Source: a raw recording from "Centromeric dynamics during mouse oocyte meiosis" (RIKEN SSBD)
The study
Confocal time-lapses of mouse oocytes on SUMO, PIAS ligases, Sgo2 and PP2A at centromeres, and on centromeric cohesion.

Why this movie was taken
It is one of several recordings of oocytes expressing dominant-negative PIAS tethered to kinetochores through CENP-C. Here the linker is, by its name, a cleavable Rec8 fragment (mNeonGreen-PIAS(dn)-Rec8f-CENP-C); a companion set uses a version named non-cleavable (nc). Rec8 is a meiotic cohesin subunit. Left panel: green is mNeonGreen on the fusion, magenta is H2B-mCherry (chromosomes), as a maximum projection of 10 planes 2.6 µm apart. Right panel: transmitted light, middle plane only. The field is 30 µm wide (0.119 µm per pixel). There are 147 frames, about 6.02 min apart, from 0 to 879 min; 3 are missing and black. The stage at the first frame is not recorded, and no treatment time is given. Whole-field jumps are probably microscope re-centring. Images are smoothed, with gamma 0.8 and fixed contrast per channel; bleaching is uncorrected and weak signal may be mostly background. Depth is lost in the projection. The recording was not chosen for what it shows.

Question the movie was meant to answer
The record states none; presumably, where is the tethered fusion over time, and how do the chromosomes behave in its presence?

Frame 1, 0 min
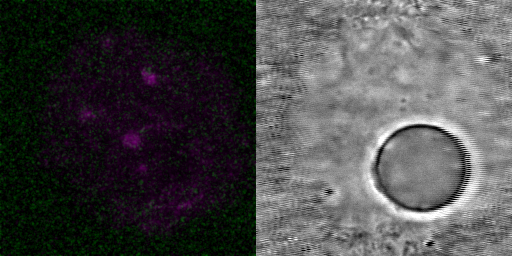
The system is a fully grown or nearly grown mouse oocyte, apparently still in prophase I arrest, with its nucleus (germinal vesicle) intact. The transmitted light supports this: a smooth nucleolus about 11 µm across lies off-centre in clear nucleoplasm, and H2B-mCherry faintly fills a domain over 20 µm wide. H2B is enriched in a few clumps, probably clustered pericentromeric heterochromatin, one of them at the projected nucleolar edge; no condensed bivalents are visible.

On meiotic resumption, an oocyte normally breaks down this envelope, condenses its bivalents and builds a spindle. In anaphase I separase cleaves Rec8 along the chromosome arms, while Sgo2–PP2A protects centromeric Rec8 so that sister chromatids stay together until meiosis II. PIAS proteins are SUMO ligases, and the dominant-negative form, carried to kinetochores by CENP-C, should interfere with SUMOylation there. The Rec8 fragment is presumably a separase-cleavable link, so cutting it could release mNeonGreen-PIAS(dn) from its anchor.

mNeonGreen shows no convincing centromeric foci, only speckle much like that outside the nucleus. The fusion is probably still too scarce to detect, perhaps because its expression has just begun; H2B-mCherry is weak too. Tethering therefore cannot yet be judged.

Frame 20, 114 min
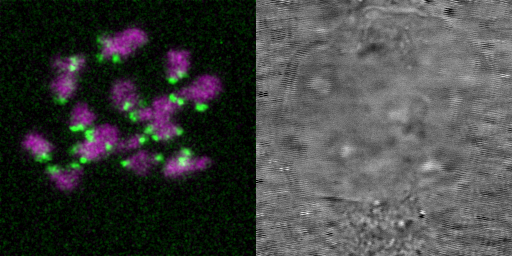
The oocyte has resumed meiosis and entered prometaphase I. H2B-marked chromatin was already gathering into coarse masses by 60 min, while the nucleolus was intact; the nucleolus was smaller at 66 min and gone by 72, together with the smooth nuclear outline, placing germinal vesicle breakdown in about that interval. Faint arcs bordering the clear zone show again at 96–114 min, so remnants of the nuclear boundary probably linger. CDK1 activation probably drove both steps. The chromatin then shortened into compact, separate bodies, probably bivalents, still scattered about 23 µm across with no metaphase plate.

Tethering can now be judged. mNeonGreen-PIAS(dn)-Rec8f-CENP-C formed faint foci by 78 min and bright, often paired ones by 114 min, mostly near chromosome ends, as expected for telocentric mouse centromeres. In sibling oocytes with a cleavable or non-cleavable tether, foci also appear within about 10 min of nucleolar loss, whenever that loss falls. Access after envelope breakdown, or stronger CENP-C binding as CDK1 rises, therefore fits better than slow accumulation of translated protein alone. Many foci face the group's interior, perhaps toward a central microtubule mass, which is unlabelled. The fusion's retention suggests a still-uncut linker, as expected before separase activation.

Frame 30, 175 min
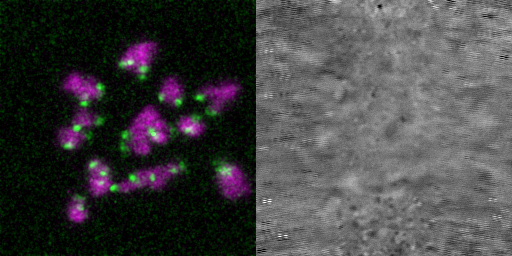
The oocyte stays in prometaphase I: its chromosomes are being sorted and turned, but not yet congressed. The H2B-marked bodies now stand further apart, and the crowded centre has loosened into a few discernible groups. The set still spans about 22 µm with no plate.

Around the edge, many arms point outward while the mNeonGreen foci face inward. This strengthens the idea that kinetochores engage a central microtubule mass while arms are pushed off it, as when the prometaphase belt forms in other mouse oocytes. Some central bodies show foci at opposite ends from 144 min, possibly early stretching of homologous centromeres, though overlap in projection could mimic this.

The fusion stays focal, giving no sign of linker cleavage, as expected with separase still inhibited.

The arcs bordering the clear zone remain distinct to 138 min and fade by 144, so remnants of the nuclear boundary outlast nucleolar loss by about an hour.

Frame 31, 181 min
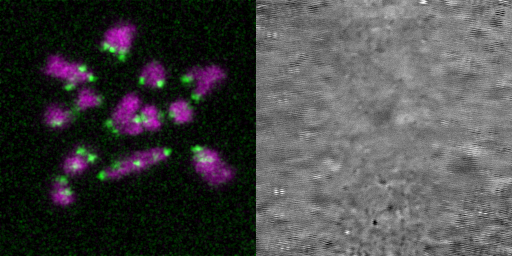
The oocyte is still in prometaphase I, and its chromosomes are making small, individual movements rather than congressing. The shift of nearly 3 µm shared by the whole set is probably re-centring or drift. With that discounted, two neighbouring H2B-marked bodies on one flank part by roughly 2 µm, another pulls about 1 µm from the end of the long body, and the central mass resolves into two parts. The set still spans about 22 µm, with no plate. Intermittent kinetochore capture and pushing on the arms by unlabelled microtubules could drive this, though rotation in depth would look similar.

The long body carries mNeonGreen foci at both ends and others between, about 8 µm end to end. That suits two overlapping or adjoining bivalents better than one stretched bivalent, especially since only about 13 bodies are discernible where a mouse oocyte should have 20 bivalents. The stretching I suggested earlier therefore remains unproven here.

Foci stay bright at peripheral chromosomes, mostly facing inward, with no sign of fusion release.

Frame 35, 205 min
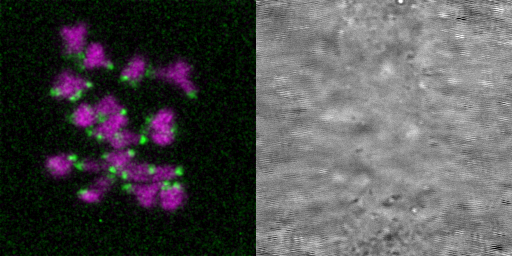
The oocyte remains in prometaphase I, but some bivalents now seem to be coming under opposing pull. The clearest is the V-shaped one at the set's edge. Its two mNeonGreen-marked centromere regions lay about 2.4 µm apart at 181 min, 3.7 µm at 193, 4.5 µm at 199 and perhaps 5.7 µm now, as the arms splayed open. Homologous kinetochores capturing microtubules from different directions would do this while chiasmata hold the homologs together. Rotation in depth could contribute, and the inner focus now abuts a neighbour's.

Other bodies, including one on the opposite flank, also carry foci on opposite sides, so the earlier inward-facing pattern is loosening.

The set has narrowed from about 22 to 18 µm along one axis, mainly because chromosomes on one flank moved in, and still forms no plate. The outermost body resolved into two by 199 min. The long body grew to about 11 µm, then became crossing strands, supporting overlapping bivalents. Foci persist, so there is no sign of linker cleavage.

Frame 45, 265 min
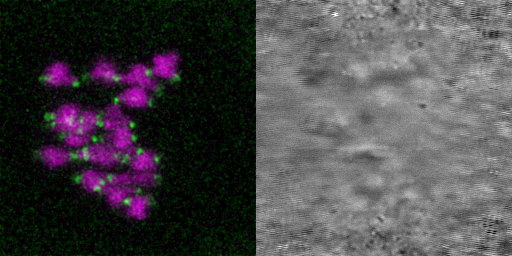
The oocyte is still in prometaphase I, but its bivalents are now turning onto a shared axis, probably as an unlabelled bipolar spindle takes shape. At 205 min most mNeonGreen foci pointed in mixed directions. From 217 min more bodies carried foci on opposite sides, and now several, including three near one end of the set, have pairs 3.5–4 µm apart, all lying roughly across the set's long dimension. Opposing pull on homologous kinetochores, resisted by chiasmata, would produce this. The outermost body is triangular, its foci at the two basal corners and its arms pointing outward, as if pushed off the spindle.

Orientation is running ahead of congression. The set has shortened from about 22 to 19–20 µm, yet its chromosomes still spread some 16 µm along the presumed spindle axis, with no lasting narrowing into a plate. Whether PIAS(dn) contributes cannot be judged without a control.

The fusion remains focal, so there is no sign of linker cleavage. Central bodies overlap too much to pair their foci reliably.

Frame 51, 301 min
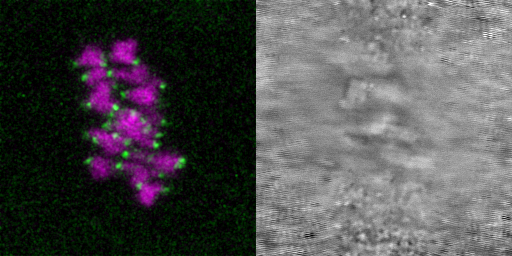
The oocyte has moved into congression: its bivalents, already mostly turned along the presumed spindle axis, are now being brought toward the equator. The H2B-marked set narrowed along that axis from about 16–17 µm to 11–12 µm by 295 min while staying 19–20 µm long across it, so it is flattening rather than shrinking. Outlying bivalents at one end of the set and on one flank did most of the moving. Unlabelled microtubules probably drive this by pulling opposing kinetochores and pushing on arms.

Alignment is still incomplete. Away from the crowded centre, many bivalents sit in two staggered columns, several with mNeonGreen foci 3–5 µm apart along the axis, as expected for homologs under opposing pull. At 301 min one bivalent juts poleward with bright paired foci leading, widening the set to about 13 µm, perhaps because its attachment or pull is unbalanced.

The fusion stays focal and no homologs separate, so there is still no sign of separase activity.

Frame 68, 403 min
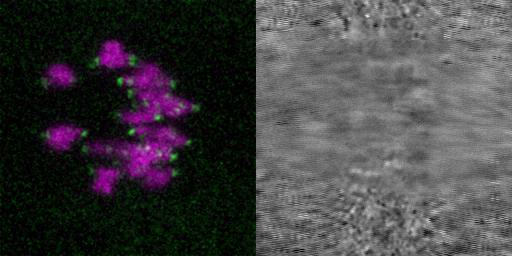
The oocyte is losing alignment rather than finishing congression. At 337 and 349 min, bivalents projected toward one presumed pole. By 367 min these had largely rejoined the group, but others then left toward the opposite pole. Two now lie well clear of the main set, so the H2B-marked chromosomes span about 18 µm along the presumed spindle axis, up from about 13 µm.

This is not anaphase. The lower displaced bivalent still carries mNeonGreen foci at opposite ends, about 5 µm apart along the axis, so both homologs appear to have moved together, still joined by chiasmata. Unstable or unbalanced attachments could let one pole win, or polar pushing on arms may be too weak. PIAS(dn) might contribute, but that needs a control.

Most other bivalents remain stretched along the axis in a loose, curved band. Foci look somewhat dimmer, possibly from bleaching or depth, but persist, so separase cleavage of the linker is not evident. The congression I described at 301 min was therefore not sustained.

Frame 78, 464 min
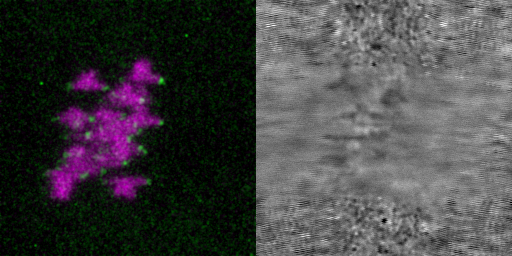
The oocyte has recovered much of its lost alignment: the bivalents that strayed toward one presumed pole have rejoined the others, so the 403 min displacement was reversible. The lower one first lagged further poleward, holding the H2B-marked set at about 18 µm along the presumed spindle axis until 421 min. By 433 min it had come back some 3–4 µm to the group, and the upper one followed more gradually. The upper one kept mNeonGreen foci at both ends on the way, as expected for a bivalent with chiasmata intact. Probably the kinetochore facing the far pole regained stronger attachment, or arms were pushed off the near pole.

From 415 to 452 min, thin, tip-marked strands up to 7–9 µm long reached toward the same pole, suggesting strongly stretched bivalents, though overlap could exaggerate their length.

The set is now an oblique band, still about 13 µm across the equator, so no tight plate has formed. Foci are dimmer but persist, with no sign of anaphase or linker cleavage.

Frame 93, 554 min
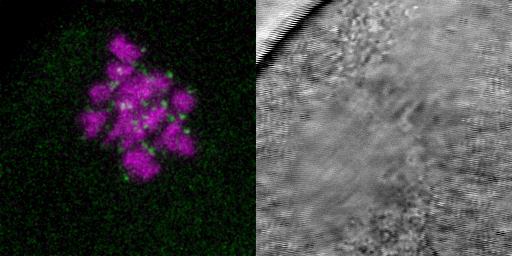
The spindle as a whole is turning, carrying its bivalents with it, and the oocyte has not entered anaphase. In transmitted light, the organelle-poor, streaked spindle zone and the chromosome band turn together by about 30–40° up to 506 min, stand roughly at right angles to their former direction by 536 min, and keep turning the same way to about 120–130° by 554 min. The oocyte surface comes into view from 524 min, and by 554 min lies about 6 µm from the nearest chromosome. Actin-driven spindle migration toward the cortex, well known in mouse oocytes, could contribute, but so could a rolling oocyte.

During the turn, most bivalents formed a tighter band, roughly 9–10 µm across the equator at 506 min, many stretched along the axis with mNeonGreen-marked ends. One bivalent nevertheless strayed toward a pole from 482 to 512 min and was no longer separate by 518–524 min, so alignment remains unstable.

The rounder, spread set at 542–554 min, with foci over its interior, probably reflects a spindle tilted toward the viewer, rather than lost congression. The fusion's persistent foci give no sign of linker cleavage.

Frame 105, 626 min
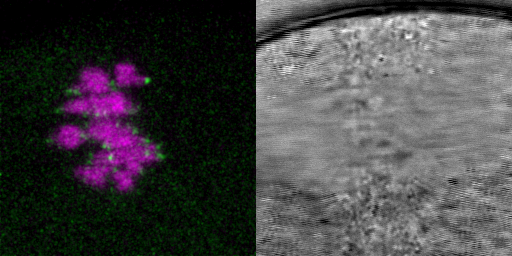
The oocyte remains in metaphase I with imperfect alignment, about nine hours after envelope breakdown. In transmitted light the streaked spindle zone and the overlying cortex rotate together by about 40°, and the spindle stays roughly parallel to the surface. This favours rolling of the whole cell over the inward-to-cortex migration I offered at 554 min, although a spindle gliding beneath the surface would look similar because the microscope probably re-centres on the chromosomes. The nearest chromosome is still about 6 µm from the surface, so it has come no closer.

As the spindle comes into side view, by 602–614 min, its bivalents form a broad band with mNeonGreen foci along both poleward edges, supporting my tilt reading. Homologs are thus probably bioriented and still joined, but the H2B-marked band is 11–12 µm deep. By 626 min one body protrudes toward a pole, so chromosomes are still slipping out of line. Such unstable attachments could keep the spindle checkpoint, and so separase inhibition, active. The chromosomes have not split into two sets, and the persistent foci give no sign of linker cleavage.

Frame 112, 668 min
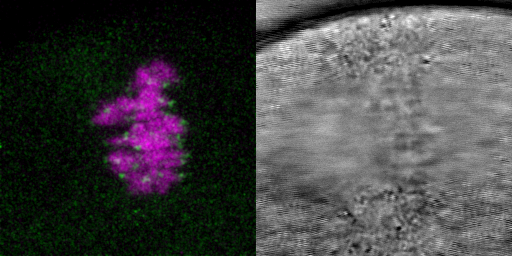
The oocyte is still in metaphase I, and its bivalents keep correcting and losing alignment without starting anaphase. At 650 min an H2B-marked strand tipped with mNeonGreen foci reached 2–3 µm toward one presumed pole, but it was gone from that edge by 662 min, as the lower bivalents settled into parallel, axially stretched rows. That part of the band is now about 9 µm deep, with foci lining both poleward edges, supporting biorientation. Nearer the cortex, another body juts toward the opposite pole, so alignment remains incomplete.

Probably homologs are pulled both ways while chiasmata hold them together, and an unbalanced attachment occasionally lets one pole win before it is corrected. The rows up to 9 µm long probably combine overlapping bivalents.

The whole set also shifts several micrometres roughly parallel to the surface; spindle movement, cell rolling or re-centring could explain this. A faint mNeonGreen haze lies on both the cortical and the deep side of the spindle, as expected of unbound fusion in the cytoplasm or of background; because foci persist undimmed, it does not establish linker cleavage.

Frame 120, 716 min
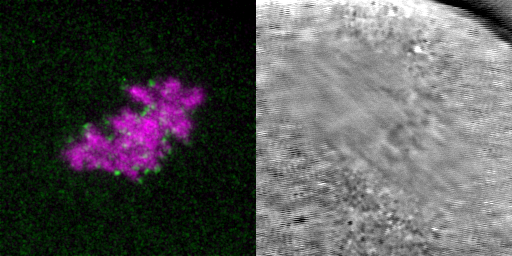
The oocyte is still in metaphase I; its bivalents again lose and regain alignment without anaphase. From 686 to 692 min, an H2B-marked body sat clearly poleward of the band, with others trailing on the same side. By 698 min they had largely closed up, and at 710 min parallel, axially stretched bivalents formed a band about 8–9 µm deep, with mNeonGreen foci along both edges. That repeats the earlier cycle, probably unbalanced attachments being corrected while chiasmata hold homologs together. Correction remains incomplete: at 716 min a body juts poleward again. The strayed body's visible foci faced the band, so its arms, rather than its centromere, may have led; a dim outer focus could be missed.

The streaked spindle zone, chromosome band and cortex turned together by roughly 35–45°, supporting cell rolling. The chromosomes came no closer to the surface, now about 7–8 µm away, so there is no evidence of migration.

Persistent foci, no dimmer than before, give no sign of linker cleavage. The cytoplasmic haze is only about a tenth brighter on the cortical and deep sides alike, a slow rise rather than a burst of release.

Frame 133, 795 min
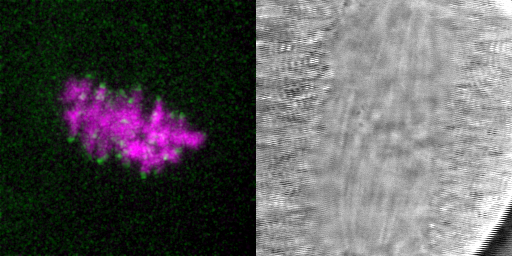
The oocyte is still in metaphase I, about 12 hours after envelope breakdown, and its bivalents now hold alignment somewhat better. At 728 min they splayed apart, with foci-tipped strands reaching toward both presumed poles. By 759 min they had mostly closed up, and since 771 min the H2B-marked band has stayed roughly 9 µm deep, with mNeonGreen foci along both poleward edges. No body now lies free of the band, but a few narrow tips, some carrying foci, extend poleward, as expected of bivalents under tension. The band is slightly oblique to the spindle axis at 795 min.

In transmitted light, streaks on both sides of the chromosomes run along an organelle-poor zone, supporting a bipolar spindle. Streaks and chromosomes turned together by about 60°, and the spindle remains roughly parallel to the nearest surface, at least 6 µm from the chromosomes. This again fits cell rolling rather than migration.

Improved alignment has not triggered anaphase. Residual checkpoint signalling could be holding separase inactive, but other causes are possible. The dim foci persist, giving no evidence of linker cleavage.

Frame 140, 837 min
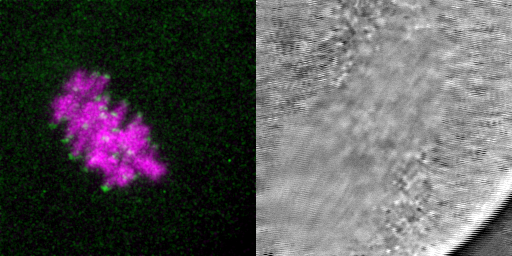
The oocyte remains in metaphase I, and its bivalents now keep alignment with only small, local excursions. From 801 to 831 min, individual bivalents fray from the edges: two reach toward one pole at 807 min, tipped with mNeonGreen foci, and one at the end of the plate splays out at 819 min. By 837 min the H2B-marked band is compact again, about 8 µm deep, with foci along both poleward edges. Biorientation with intact chiasmata probably keeps homologs under tension, so imbalances now cause small displacements rather than strays.

Streaks, chromosome band and nearest cortex turn together by about 30–40°, again fitting cell rolling. The chromosomes lie some 8 µm from the surface, so there is no evidence of migration. Granular organelles flank the organelle-poor spindle zone, probably excluded by its microtubules; they seem to appear from 801 min because only the central strip of the transmitted image resolves granules, and turning carries the spindle's flanks into it.

Foci still mark centromeres and homologs stay together, so neither linker cleavage nor anaphase is evident.

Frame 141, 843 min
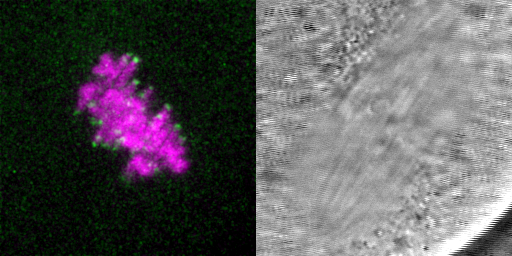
The oocyte remains in metaphase I, and its bivalents show only local readjustment rather than separation. The H2B-marked band is still about 8–9 µm deep, with mNeonGreen foci along both poleward edges, several tipping narrow projections toward one presumed pole. This fits homologs held together by chiasmata under opposing kinetochore pull. One bivalent near the cortical end now stands out more distinctly from its neighbours, but it has not left the band.

Streaks are clearer in transmitted light and run across the band along the presumed spindle axis, further supporting a bipolar spindle, though a slight focus change could reveal them. The chromosomes move together by about 3 µm, largely parallel to the surface and still about 8 µm from it. Spindle sliding, cell movement or re-centring could do this, so it is not evidence of migration.

A focus on the distinct bivalent dims while one at the opposite end of the band brightens. That pattern suggests changing depth more than fusion release, so linker cleavage is still not evident.

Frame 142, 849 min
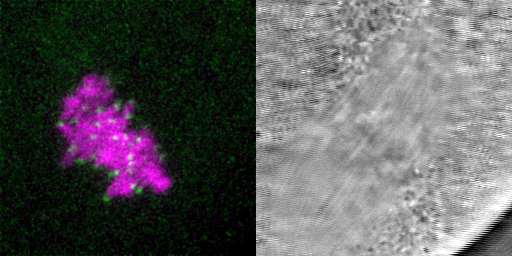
The oocyte remains in metaphase I, and its chromosomes shift together while a few bivalents readjust locally; homologs do not separate. The H2B-marked set moves about 3 µm along the presumed spindle axis, largely undoing its shift of 6 min earlier, and stays about 8 µm from the surface. Because this movement runs parallel to a smooth surface, which would look much the same if it slid along with the chromosomes, re-centring explains it as well as spindle movement within the cell does.

The distinct bivalent near the cortical end stretches toward one presumed pole, and a thin H2B strand frays the same way near the opposite end, deepening that part of the band from about 9 to 10–11 µm. Unequal pull on linked homologs probably explains both.

More mNeonGreen foci now overlie the band's interior, so it may have tilted or rolled. The distinct bivalent's dimmed focus has brightened again, while the bright one at the other end has faded. This supports changing depth over linker cleavage.

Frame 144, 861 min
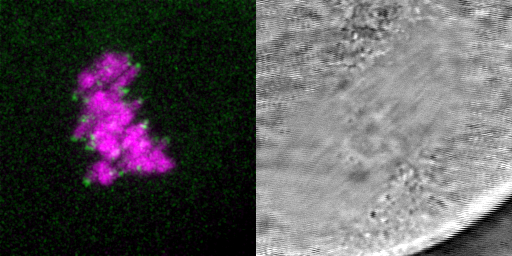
The oocyte remains in metaphase I, but alignment is slipping again: the distinct bivalent near the cortical end, still joined to the band at 855 min, stands clear of it by 861 min. Relative to its nearest neighbours it moved roughly 2 µm toward the presumed pole. mNeonGreen foci lie at its outer and inner ends, about 4 µm apart, so it is probably a whole bivalent with chiasmata intact rather than a homolog segregating, though the inner focus could belong to a neighbour. Unequal pull, perhaps after one kinetochore's attachment weakened, would explain this. My suggestion at 837 min that imbalances now cause only small displacements was premature.

The other H2B-marked chromosomes stay in one band, some clearly stretched along the axis. Foci shift from its interior to both poleward edges, as expected if the band has tilted back into side view. Band and cortex turn together by about 10–15°, their separation nearly unchanged, fitting cell rolling rather than migration. The persistent foci give no sign of linker cleavage.

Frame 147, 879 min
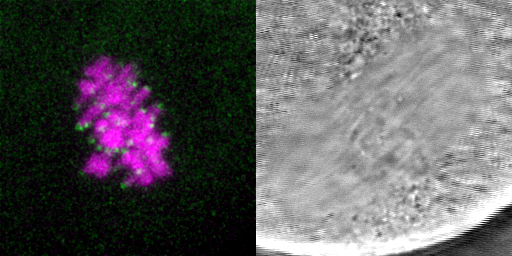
The oocyte is still in metaphase I as the recording ends, over 13 hours after nucleolar loss; its bivalents remain under tension but not fully aligned. Through 867–873 min, bivalents away from the cortical end draw out into slender, parallel H2B-marked rods along the spindle axis, several with mNeonGreen foci at their poleward tips, as expected for linked homologs under opposing pull. The distinct bivalent neither rejoins the band nor moves clearly further poleward, so its imbalance persists uncorrected. Its outer focus fades by 879 min as more foci overlie the band's interior, suggesting another tilt more than fusion release.

Spindle streaks remain aligned with the stretched bivalents, and the chromosomes stay roughly 7 µm from the surface, giving no clear evidence of migration.

The fusion stayed at centromeres without visible anaphase, so the movie does not test whether separase cuts the linker. Five sibling oocytes, three with this fusion and two with the non-cleavable version, separated their homologs about 6–8 hours after nucleolar loss, so carrying the tethered PIAS(dn) does not by itself prevent anaphase. Persistent checkpoint signalling from unstable attachments could explain this oocyte's delay, but its expression level, health or imaging stress could too.

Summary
The mouse oocyte resumes meiosis, condenses its chromosomes into bivalents, and uses opposing spindle pull, resisted by chiasmata, to align them before separase lets homologs part. At 0 min the germinal vesicle was intact. H2B-marked chromatin gathered by 60 min, and the nucleolus vanished between 66 and 72 min; arcs of the old nuclear boundary lingered to 138 min. mNeonGreen-PIAS(dn)-Rec8f-CENP-C appeared as faint foci at 78 min and bright ones by 114 min.

Through prometaphase I, bivalents were scattered over about 22 µm. By 265 min many lay along a shared axis, and by 295–301 min they had congressed into a loose band. Some strayed toward a presumed pole by 403 min, then rejoined by 433–464 min. Similar cycles recurred, although the band tightened to about 8–9 µm deep by 771–837 min. One bivalent slipped out again at 861 min and had not realigned by 879 min. Homologs never visibly separated, so the oocyte ended in metaphase I, over 13 hours after nucleolar loss. The cause of this delay is not established.

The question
The movie answers the presumed question partly. Where the fusion sits is fairly clear: no convincing foci at 0 min, then foci mostly at chromosome ends from 78–114 min. They lie on opposite sides of many bivalents at 265 min and along both poleward edges of the band at 837 min. Their contrast falls to less than half of its 114 min level by about 500 min, then holds to 879 min; bleaching and depth prevent a measure of how much fusion remains bound.

Chromosome behaviour is also clear: bivalents orient and congress, but alignment is unstable (301, 403, 464, 861 min) and no anaphase is seen. The tether alone does not dictate this: three sibling oocytes with the same fusion and two with the non-cleavable version entered anaphase I about 6–8 hours after nucleolar loss. Whether PIAS(dn) contributes to the instability here still needs oocytes without it. Linker cleavage is untested because anaphase never occurred.

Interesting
1. Bivalents with foci at both ends strayed and returned (403–464 min), suggesting that attachments are lost and corrected while chiasmata hold. I am confident of the straying, less so of the mechanism. Loss of Sgol2 in mouse oocytes impairs congression and biorientation, overstretches bivalents and hinders checkpoint silencing (PMC3816256), so weakened Sgo2 function is one candidate, not shown here. Imaging kinetochores, microtubules and Mad2, with untethered PIAS(dn) and ligase-active controls, would test it, as would brief Aurora B/C inhibition.

2. Fusion foci emerged around germinal vesicle breakdown. In the five siblings they also appeared within about 10 min of nucleolar loss, although that loss came at different times in the recordings. Nuclear access or CDK1-dependent CENP-C binding therefore fits better than accumulating translation alone; which of them acts is open. Holding oocytes in prophase arrest while expression continues, then releasing them, would help separate these, as would a CENP-C reporter without PIAS.

3. The spindle turned through most of a circle between about 464 and 879 min, yet showed no clear migration: chromosomes stayed about 6–8 µm from the visible surface while band and cortex turned together, probably as the cell rolled. A spindle gliding beneath the surface would look similar if the microscope follows the chromosomes. Migration toward the cortex could be stalled, or already finished before the surface came into view at about 524 min. My confidence is moderate at best, since only one plane shows the surface. Whole-cell three-dimensional imaging with tubulin and actin markers would decide.

